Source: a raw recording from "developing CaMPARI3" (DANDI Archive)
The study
CaMPARI is a fluorescent calcium sensor that violet light converts permanently from green to red while calcium is high. Its fluorescence also dims reversibly on binding calcium, opposite in sign to GCaMP. CaMPARI1 and candidate variants were expressed in mice with viral vectors and compared by two-photon imaging of living visual cortex.

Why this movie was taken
It is one of many recordings made to compare variants. Mouse phpV17-2 (P60) expressed CaMPARI1 variant 17 after retro-orbital injection of a PHP.N-capsid virus. It was recorded during visual stimulation of unstored type and timing, at 950 nm and, by the recording's name, 100 µm deep. Left: fluorescence, darker when calcium rises. Right: same area, fall below each pixel's 85th percentile in the clip, in noise units, from 1 (black) to 16 (white); whiter means more dimming. 150 frames, 0.4 s apart, 0 to 59.6 s, each averaging 12 raw frames, from late in the recording (7517-9316 of 9640). It is a 172x172 px crop of a 512x512 field, enlarged 2-fold and smoothed; crop and excerpt were chosen using the authors' traces, not at random. Scale unknown; orientation may be rotated or mirrored. Motion and bleaching are uncorrected; faint flickering mottle is noise, and movement, bleaching, stray light or vessel shadows can also appear on the right. No violet-light times are given.

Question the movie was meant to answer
Does this variant's fluorescence change during the recording, and if so where, when and how reversibly?

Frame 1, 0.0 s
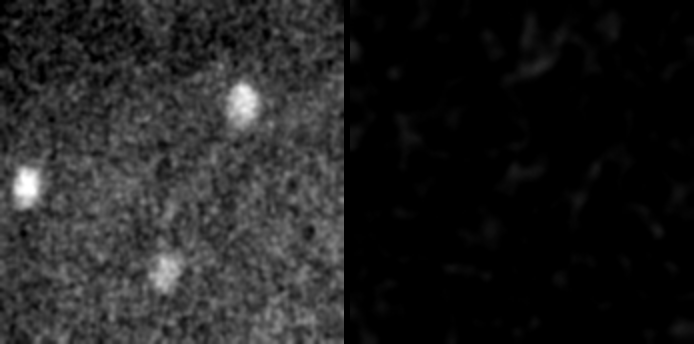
Neurons in the upper visual cortex of a living mouse are carrying CaMPARI1 variant 17. Three compact, bright bodies, probably neuronal somata, stand out from a diffuse haze that is most likely neuropil, the mesh of fine dendrites and axons holding sensor too thin to resolve. The somata differ in brightness, which could reflect viral dose, focal depth or resting calcium, and one frame cannot separate these. The darker tissue along one edge of the field could be shadowed by a surface vessel or hold less sensor.

When such a neuron fires, voltage-gated channels admit calcium. The sensor's calmodulin binds it and the green chromophore dims, then brightens again as pumps and exchangers clear the ion. Permanent conversion needs violet light as well, and none is documented here, so the reversible dimming is what this clip can test, in cell bodies and in neuropil, where inputs summed over many processes could dim the haze together.

At this moment the tissue appears quiet. The dimming map is nearly black over all three somata, and its faint scattered patches are at noise level. The cells therefore sit near their own bright baseline for the clip, consistent with low calcium, although that baseline is relative and gives no absolute concentration.

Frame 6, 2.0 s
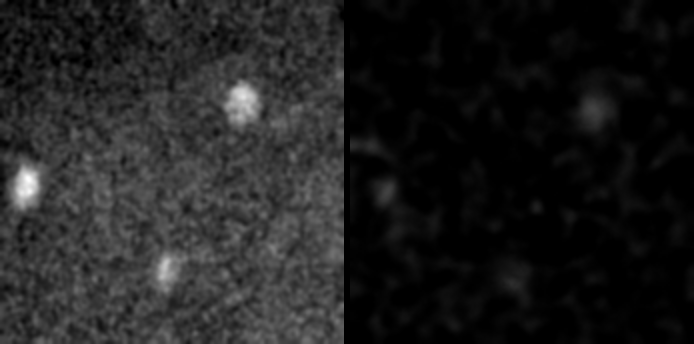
The three somata begin to dim, starting in one cell and then in the other two, which fits a modest calcium rise but does not yet prove one. The soma nearest the dark-edged tissue leads, its dimming emerging from noise at about 0.8 to 1.2 s and reaching 8% by 2.0 s. The brightest soma and the faintest follow from about 1.2 to 1.6 s, each losing 6 to 7%. If this is calcium, spikes are probably admitting it faster than pumps clear it, so more of the sensor sits in its dim, calcium-bound state. Near-shared timing could come from common visual drive.

The neuropil dims too, by about 1.5% of the recorded intensity, too thinly spread to stand out in the dimming map. Shared synaptic input could load many fine processes at once, but a field-wide loss of brightness would look similar. Sideways movement is less likely, because the tissue keeps its place; a small focal shift remains possible. Neither recovery nor a plateau has appeared, so reversibility remains untested.

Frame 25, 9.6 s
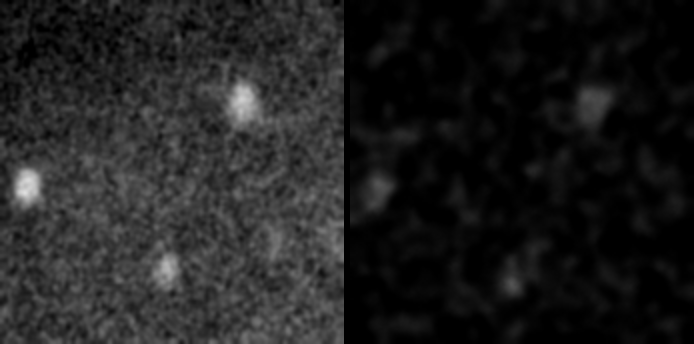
The neuron nearest the dark-edged tissue stays modestly dimmed through most of this interval, as expected if calcium entry keeps pace with clearance, perhaps through continued firing. Its signal recovers partly at 8.4 to 8.8 s, then falls again by 9.6 s. The brightest soma is most dimmed at 3.2 to 3.6 s, about 10% below its start, and climbs back towards baseline by 8.4 s. The faintest recovers partly around 4.4 s, dims again from 5.2 to 7.2 s and has nearly recovered by 8.4 s. The early dimming was therefore weak but not permanent.

That partial reversal fits calcium leaving the sensor and argues against steady bleaching or one lasting focal shift. Between 9.2 and 9.6 s all three somata and the neuropil drop together. The somata lose about 3 to 5%, the haze about 1%, so a shared volley with synaptic input is plausible, and a field-wide brightness change may add to it. The neuropil shows no distinct localized response, and the tissue holds its place.

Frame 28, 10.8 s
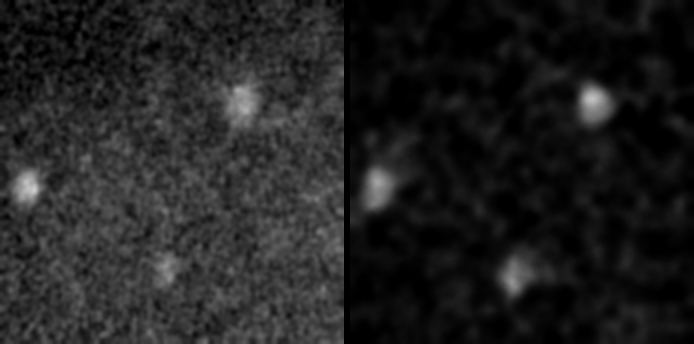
All three neurons now dim together, more strongly than at any earlier point, as expected if a shared burst of activity is loading them with calcium. The dimming deepens at each step from 9.6 to 10.8 s and comes to cover most of each soma, and by 10.8 s each cell has lost about 16 to 18% of its recorded brightness at the start. A climb lasting over a second probably reflects repeated spikes adding calcium faster than it is cleared, perhaps with slow sensor binding; common visual drive could align the cells.

The surrounding neuropil dims with them, to about 3% below its start. That is a much smaller share of the recorded signal, and still only about half the somatic loss once the dark floor of the image is allowed for. A field-wide brightness loss could therefore explain part of the somatic dimming but not all; stimulus-driven synaptic calcium in fine processes is as likely for the haze. Sideways movement is not evident, though a small focal shift remains a rival. Faint dimming also spreads beside the brightest and faintest somata; this could be proximal dendrites or out-of-focus cell signal. Recovery has not begun.

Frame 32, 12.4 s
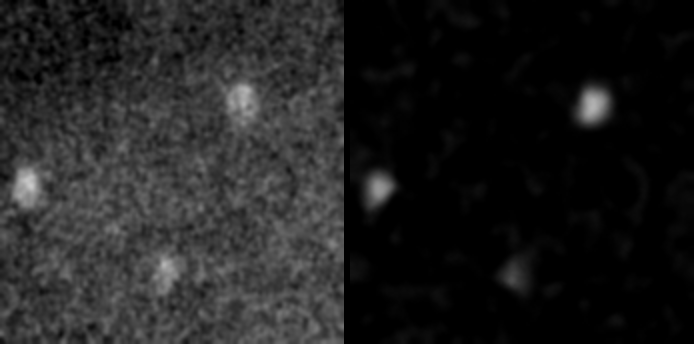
All three neurons pass their calcium peak and begin to recover, as expected if firing slackens and clearance overtakes entry, letting calcium leave the sensor. The faintest cell is most dimmed at about 11.2 s and roughly half recovered by 12.4 s. The other two keep dimming until about 11.6 s, then brighten again without reaching baseline; the neuron nearest the dark-edged tissue dims most, by about a quarter of its recorded brightness, and stays most dimmed.

At the peak, dimming fills that neuron's soma evenly and the cell keeps its place, which favours calcium over sideways movement. The staggered peaks also fit separate activity in each cell, though a focal shift could affect cells at different depths unequally.

The neuropil reaches its lowest point at 11.2 s, and has regained most of its brightness by 12.4 s while all three somata are still well down. A field-wide loss therefore cannot account for the lasting somatic dimming. Brief synaptic input could explain the haze, although so quick a return might include some field-wide brightening. The faint spread beside the brightest soma has gone by 12.4 s.

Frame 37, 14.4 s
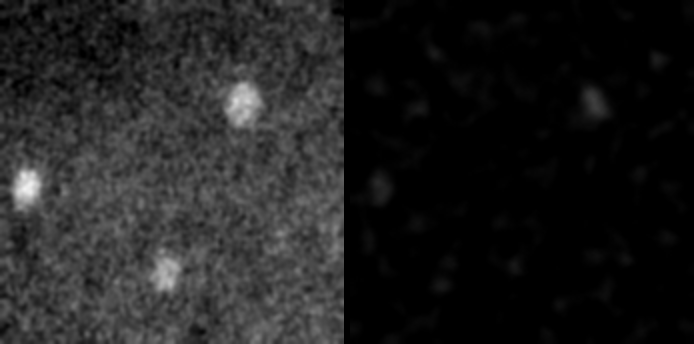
All three neurons recover most of the way to their bright baseline, as expected if firing has subsided and pumps and exchangers are lowering calcium, so the sensor releases the ion and its chromophore brightens. By 14.4 s the faintest cell has regained roughly 85% of its loss, the brightest nearly three quarters and the neuron nearest the dark-edged tissue about 60%, leaving it a weak, off-centre remnant. The two cells that were more dimmed at 12.4 s lag, so unequal calcium loads could explain the order without different clearance rates.

Half of each response is gone within about 1.6 to 2.4 s of its peak. Purified CaMPARI1 releases calcium at 0.29 per second, a half-time near 2.4 s (PMC6202339), so the sensor's own unbinding, as well as clearance, may set this pace; the rate for variant 17 is unknown. The large response is already largely reversible, which argues against bleaching or permanent conversion as its cause.

The smooth return, with each soma in place, fits calcium better than brief jitter, although a slow return to focus could also make the somata brighter. The neuropil is back near its baseline.

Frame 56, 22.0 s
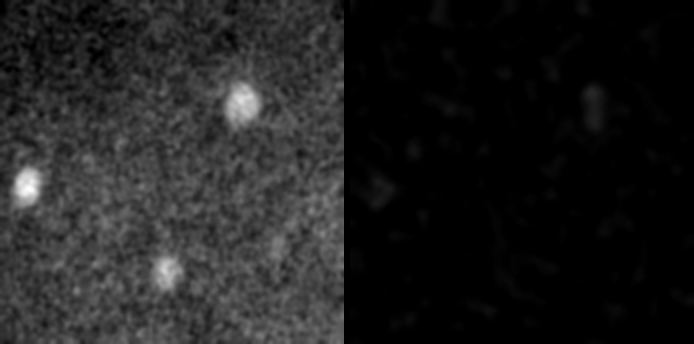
All three neurons finish recovering, then show a second dimming, about half as deep as the large one, that has largely reversed by 22.0 s. By 16.8 s the dimming map is at noise over every soma, including the neuron nearest the dark-edged tissue. The large response therefore left no visible lasting loss, as expected once calcium returned to its resting level and the sensor released it.

The faintest and brightest cells begin to dim at about 17.6 s, with the neuropil, and the neuron nearest the dark-edged tissue joins about half a second later. All three are most dimmed at 19.2 to 19.6 s, by 8 to 12%. Fewer spikes, adding less calcium than before, could explain this. The onset comes about 8 s after the previous one, as a repeating stimulus might produce.

The neuropil loses only about 1.5%, with no localized response, and is recovering by 20.0 s while the somata remain down, so a field-wide loss is not enough. By 22.0 s the faintest cell has nearly recovered, while the other two keep remnants.

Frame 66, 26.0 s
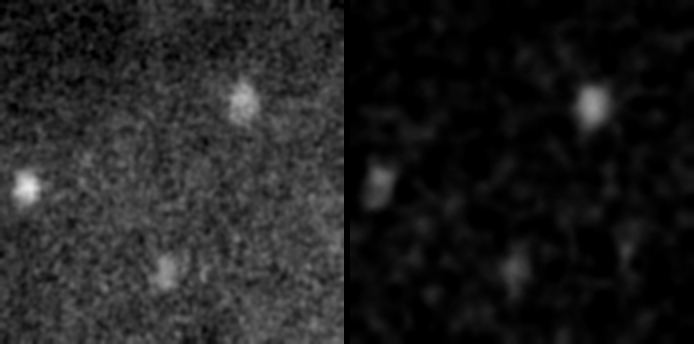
All three neurons return to baseline and then enter a new, abrupt dimming, as expected if a fresh volley of spikes is loading them with calcium. The last remnants are nearly gone by 22.8 s, so the second response was also reversible. The neuron nearest the dark-edged tissue sags slightly from about 23.6 s. Between 25.2 and 26.0 s all three somata then drop together by 8 to 9%, and that neuron, starting lower, ends the most dimmed, its dimming filling the soma. The onset again follows the previous one by about 8 s.

The surrounding haze dims too, in patches across much of the field, including one over a faint structure in the neuropil that could be a process or an out-of-focus cell. Shared synaptic input, perhaps visual, could raise calcium in many fine processes together. A field-wide brightness loss fits as well, but is unlikely alone: allowing for the dark floor of the image, the somata lose about twice the fraction the neuropil does. The cells keep their places. Recovery remains to be seen.

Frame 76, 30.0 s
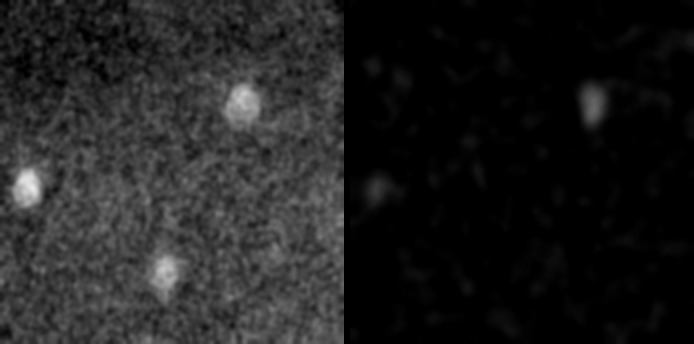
The three neurons peak and then recover at different times, as expected if each stops firing on its own schedule and pumps clear its calcium. The faintest cell is most dimmed at about 26.4 s, half recovered within about 2.5 to 3.5 s and back at noise by about 30.0 to 30.4 s. The brightest stays moderately dimmed until 29.2 s, then recovers quickly but keeps a remnant at 30.0 s. The neuron nearest the dark-edged tissue holds a strong dimming from 26.4 to 28.4 s, then recovers steadily but incompletely. Simple unbinding from the sensor would give a decay from the start, so that plateau more likely reflects continued spiking balancing clearance.

The neuropil patches fade by about 27.2 to 28.0 s, while the leading soma is still near its peak. A field-wide loss therefore cannot account for the somatic response, though it may have added to its onset; brief shared synaptic input remains possible. The order of recovery repeats that of the first large response, which fits consistent differences in calcium load. The somata keep their places, so the leading soma's narrowed remnant need not mean movement: the faint edge of a partly recovered cell sinks into the haze.

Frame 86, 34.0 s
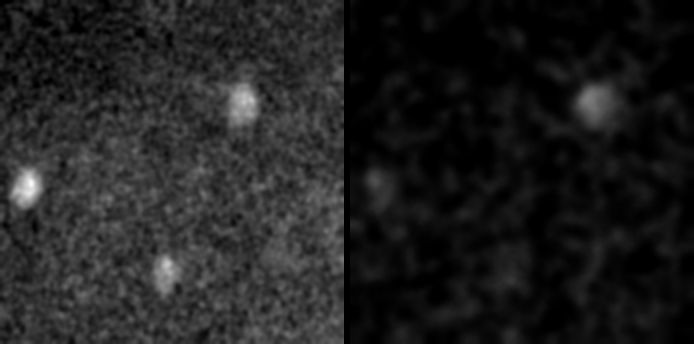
The neuron nearest the dark-edged tissue recovers most of the way, then dims again abruptly by 34.0 s. Most of its remaining dimming goes by 30.8 s, and a faint tail fades almost to noise by 32.8 s, as expected if clearance has nearly restored resting calcium. The other two neurons are already at noise by 30.8 s, so this third response was also largely reversible.

Between 33.2 and 34.0 s all three somata drop together, by about 7 to 11% of their recorded brightness, again about 8 s after the previous onset. The leading cell ends the most dimmed because it had not fully recovered, not because it falls faster. A shared volley of spikes could explain this.

The neuropil dims in patches across the field at the same time, to near its lowest level. Allowing for the dark floor of the image, it has lost almost as large a fraction as the somata. So far, stimulus-driven calcium throughout the tissue and a field-wide brightness loss fit equally well; only a lasting or cell-specific fall could separate them. The tissue keeps its place, so sideways movement contributes little. Recovery from this response is still untested.

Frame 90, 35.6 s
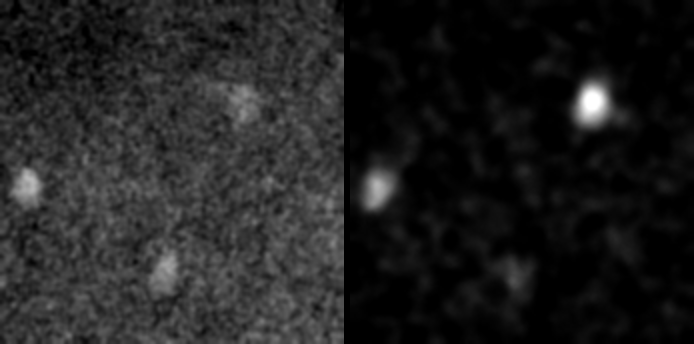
The neuron nearest the dark-edged tissue enters a very deep dimming, matching its deepest so far, as expected if sustained spiking loads calcium faster than pumps remove it. Its dimming deepens at every step from 34.0 to 35.6 s, steepest up to about 35.2 s, until the raw soma barely stands above the haze and its core reaches the top of the map's range, as it did near 11.6 s. The brightest neuron climbs in parallel but less far than at 11.6 s. The faintest pauses after its initial fall and dims only a little more, so any shared drive recruits the three cells unequally.

The neuropil stops falling at 34.0 s and begins to recover while the somata keep dimming, so a field-wide brightness loss cannot explain this further rise.

A faint structure beside the leading soma brightens briefly from about 34.8 s. It could be a process, noise, or tissue coming slightly into focus. The rest of the tissue keeps its place, and sideways displacement is not evident. Calcium probably dominates; recovery has not begun.

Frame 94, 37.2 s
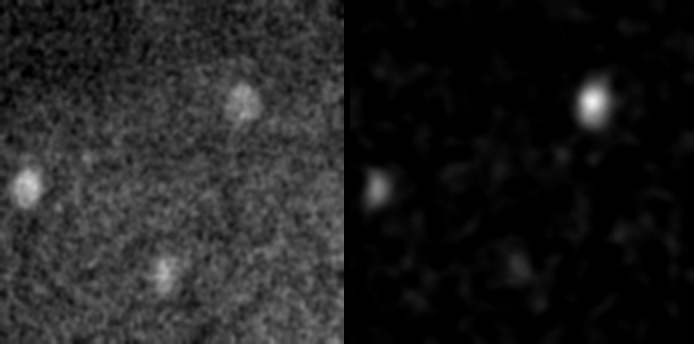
All three neurons pass their calcium peak and begin to recover, as expected if spiking slackens and pumps and exchangers overtake entry, freeing calcium from the sensor. The brightest neuron and the one nearest the dark-edged tissue turn together: both hold near their maximum at 36.0 to 36.4 s, ease by 36.8 s and brighten more clearly by 37.2 s, when the latter's raw soma becomes fuller again. The map's range hides changes in its core, but the raw signal shows the same plateau. Near-shared timing fits a drive that ends for both cells at once, even though their depth of dimming differs. The faintest cell's smaller dimming also starts to shrink.

The structure beside the leading soma blurs into the haze by about 36.0 s, while that soma is still deeply dimmed. That argues against a process unmasked by the soma's dimming, and leaves a brief signal of its own, slight refocusing or noise. The neuropil has been brightening since 34.0 s, ahead of the somata. This deep response has started to reverse, but recovery is far from complete.

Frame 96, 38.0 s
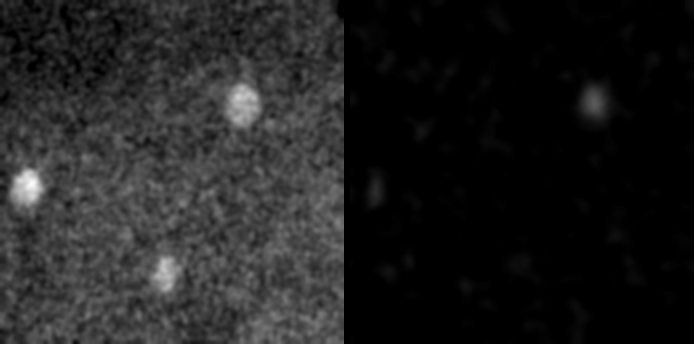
All three neurons now recover quickly, as expected if spiking has largely stopped and pumps and exchangers are clearing calcium with little new entry. The one nearest the dark-edged tissue loses about 40 to 50% of its remaining dimming between 37.2 and 38.0 s, and its raw soma becomes bright and full again. The brightest neuron keeps a weak, narrow remnant, while the faintest nears noise.

Half of the leading cell's dimming disappears in roughly 1.2 s once the fall is under way. Purified CaMPARI1 releases calcium with a half-time near 2.4 s (PMC6202339), so this variant in warm tissue appears at least as fast, and the sensor itself may limit the recovery. Slow release is then a poor reason for plateaus lasting two seconds, and continued firing more likely.

The leading soma's dimming fades in place across the cell, which favours calcium over sideways movement. The neuropil brightens too, so slight field-wide brightening or neuropil recovery may add to the speed. Full reversal is not yet shown.

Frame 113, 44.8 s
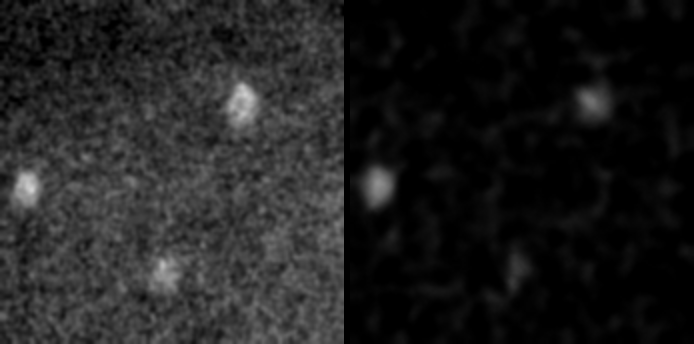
All three neurons complete their recovery, then begin a new dimming led this time by the brightest cell. By 39.2 s the map is almost at noise over every soma, and at 40.4 s it is black while the raw somata are bright and full, as expected once clearance has restored low calcium and freed the sensor. Even this deep response was therefore reversible, with no visible lasting loss.

The new onset comes about 8 s after the last. The faintest cell and the neuropil fall first, from about 41 s, and the brightest follows by about 41.6 s, pauses from 42.4 to 43.6 s, then dims strongly and evenly to 44.8 s, losing 17%. The neuron nearest the dark-edged tissue joins only after 42 s, off-centre, and loses 14%; the faintest recovers partly, then dims again, to about 11% below its 40 s level. Probably spikes are loading the brightest cell most. This change of leader, with one soma still bright while another dims, argues against a single focal shift or a uniform brightness loss.

Early synaptic input could explain the neuropil's lead; slight field-wide dimming could add to it.

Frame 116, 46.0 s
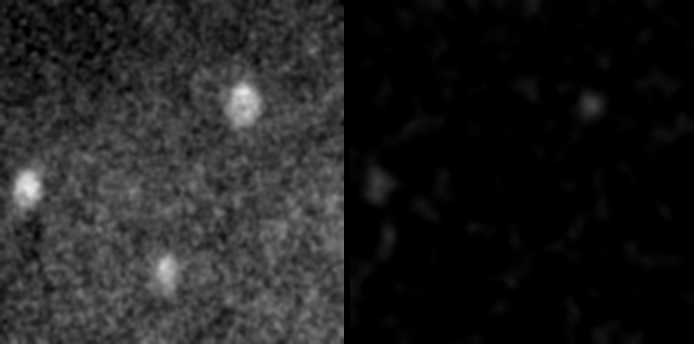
All three neurons pass the peak of this response and recover most of the way within about a second, as expected if spiking stops and clearance draws calcium off the sensor. The brightest neuron and the one nearest the dark-edged tissue stay close to their maximum until 45.2 s, then brighten quickly, keeping only weak remnants by 46.0 s. The faintest cell reaches noise first. The fall is at least as fast as after the previous deep response, supporting rapid calcium release by this sensor.

The somata become fuller as they brighten, but they and the surrounding tissue keep their places, so this is more simply the dim cell edges rising out of the haze than displacement. A thin dimmed streak beside the brightest soma persists from 45.2 s as that soma recovers; it could be a dendrite, but the raw tissue there is dark, so a shifting vessel shadow fits too. The wider neuropil is only slightly dimmed and recovers at the same time, which may add a little to the apparent speed.

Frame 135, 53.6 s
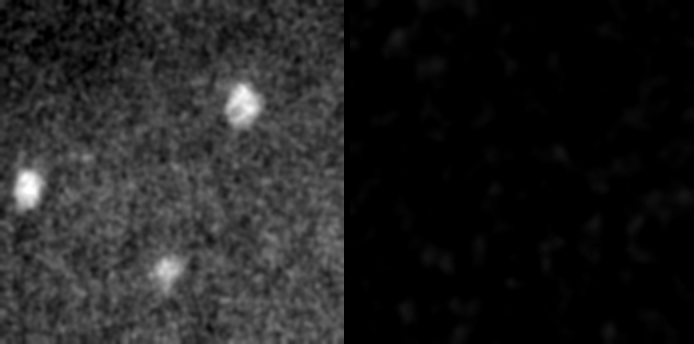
All three neurons finish recovering, then two of them respond again while the third stays bright. By 47.2 to 48.0 s the somata are bright and full and the dimming map is at noise over each, as expected once clearance has restored low calcium, so the previous response was also reversible, with no visible lasting loss. The streak beside the brightest soma has also gone, although the raw tissue there stays dark.

From about 49.2 s, again some 8 s after the last onset, the faintest cell dims by 13%, as deeply as in the previous response, and the brightest by 8%. The neuron nearest the dark-edged tissue loses only 3%, no more than the neuropil would predict. The map understates this because its baseline lies below the bright state before the fall. A field-wide loss or a common focal shift should have dimmed that third cell too, so a small volley of spikes in the other two is the better explanation.

The neuropil is lowest at 50.0 s and recovers while the faintest cell is still dimming, to 51.2 s. By 53.6 s that cell is almost back; its slightly paler look is probably the tail of this response.

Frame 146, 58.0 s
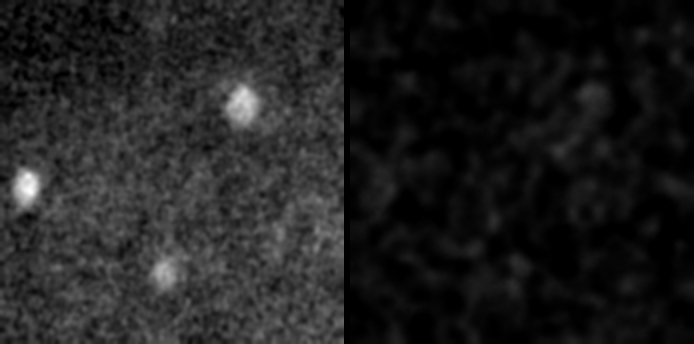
All three neurons brighten to their highest level of the clip, then drop together. At 55.2 to 56.8 s each soma is 4 to 8% brighter than at the start and the dimming map is almost black, as expected if spiking is sparse and most of the sensor is free of calcium; the neuropil is also near its brightest, so slight field-wide brightening may add. The earlier responses have therefore left no lasting loss, which argues against cumulative bleaching or conversion. The faintest soma completes its recovery by about 55.2 s.

Between 57.2 and 58.0 s the somata lose 9 to 12% of their recorded brightness and the neuropil about 3%, again some 8 s after the previous onset. In the map the somata barely exceed the mottle, because they start above its baseline. Allowing for the dark floor of the image, somata and neuropil lose similar fractions. A shared volley with synaptic calcium in fine processes, perhaps stimulus-driven, and a field-wide brightness loss both fit this first fall. The tissue keeps its place. Whether a soma-specific response follows is not yet visible.

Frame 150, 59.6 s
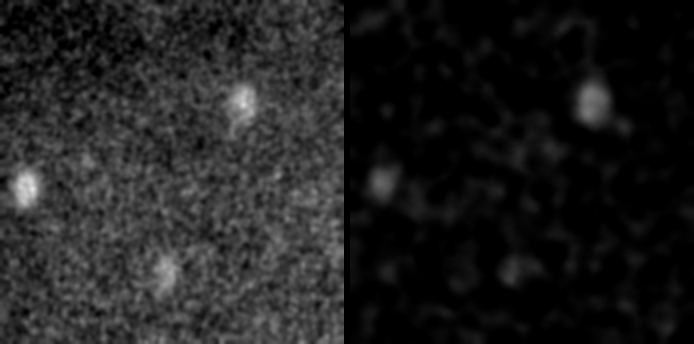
A soma-specific response does follow: all three neurons dim further, as expected if a new volley of spikes loads them with calcium faster than pumps clear it. The neuron nearest the dark-edged tissue fills with dimming and is still deepening at 59.6 s, about 20% below its level before the fall. The brightest dims until about 58.8 s and then levels off, about 15% down, and the faintest falls by about 13% early and then holds.

The neuropil recovers from 58.4 s as the leading soma keeps dimming, so a field-wide loss cannot explain this later fall; brief early synaptic input remains possible. The cells hold their places. A faint strand above the leading soma is no stronger than the mottle.

The clip ends before recovery. Across it, this variant's dimming was strongest in the somata, repeated and, in earlier responses, reversible within seconds; calcium is the likeliest cause. Dimming began about every 8.0 s, eight times in all, in somata and neuropil alike. That regularity suggests a repeating visual stimulus, though no stimulus record confirms it.

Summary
Three neurons in mouse visual cortex report calcium through CaMPARI1 variant 17. Spikes probably admit calcium through voltage-gated channels; calcium-bound sensor dims, then brightens as pumps and exchangers clear the ion and the sensor lets it go. Dimming begins eight times, about every 8.0 s. After a weak, fluctuating start from about 0.8 to 1.4 s, all three somata dimmed strongly together near 11 s and returned to baseline by about 16.8 s. A response half as deep, around 19.2 s, reversed by about 22.8 s. Later ones peaked around 26.4 to 28.4 s, 36 s (as deep as at 11 s in the neuron nearest the dark-edged tissue, shallower in the others), 44.8 to 45.2 s (led by the brightest cell) and 50 to 51 s (in the faintest and brightest cells only). These also reversed, at different times in different cells, and all somata were at their brightest near 56 s. They dimmed again from about 57.4 s until the clip ended. The neuropil dimmed diffusely by about 1.5 to 4% at each onset and recovered before the somata. Calcium is the likeliest main cause; the tissue did not shift sideways measurably, though a small focal change or field-wide brightness change may add.

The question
Largely answered for this clip. The fluorescence changes in all three somata, as repeated dimming that usually develops over one to two seconds and reverses within a few: at the deepest, by 22 to 26% of the recorded intensity, or roughly half once the estimated dark floor of the image is removed. Half-recovery usually takes about 1.2 to 4 s from the peak. The frames at 12.4, 28.8, 37.2 and 45.6 s show dimming confined mainly to somata. The near-black maps at 16.8, 40.4 and 56.0 s show recovery, arguing against bleaching or permanent conversion; the last response is cut off. Attribution to calcium is likely but unproven, with no independent calcium or spike record. It is supported by cells that dim at different times or not at all, and by an unchanged pattern of fine tissue texture during responses. At some onsets (34.0 and 58.0 s) somata and neuropil lose similar fractions, so a field-wide loss is not excluded there. The 8 s rhythm suggests stimulus locking, but stimulus timing is missing; the crop was chosen for activity, so variants cannot be compared.

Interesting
1. Dimming starts at about 1.4, 9.4, 17.5, 25.4, 33.4, 41.5, 49.3 and 57.4 s. A similar 8 s rhythm appears in the somata of another recording of this mouse and of one from another variant 17 mouse, within about a second of the same phase from the start of the recording. A repeating visual stimulus is the likely cause; an internal rhythm would not be expected to keep that phase. Moderate to high confidence; test with the stimulus log.

2. The cells change rank: the neuron nearest the dark-edged tissue dominates at 36 s, the brightest at 44.8 s, the faintest at 51 s, when the first barely responds. Different stimulus preferences could cause this. Good confidence that the ranks differ, low in the cause; test with repeated, timed gratings.

3. The neuropil dims at each onset, up to about half a second or more ahead of the two brighter cells but with the faintest, and recovers first. Brighter haze loses more, as fading sensor would and added stray light would not. In other mouse visual cortex recordings, neuropil answers gratings more reliably than somata (PMC5519560), so synaptic input is a good candidate; changing blood absorption or brightness is not excluded. Low to moderate confidence; test with a calcium-insensitive second fluorophore and an axonal or dendritic sensor.

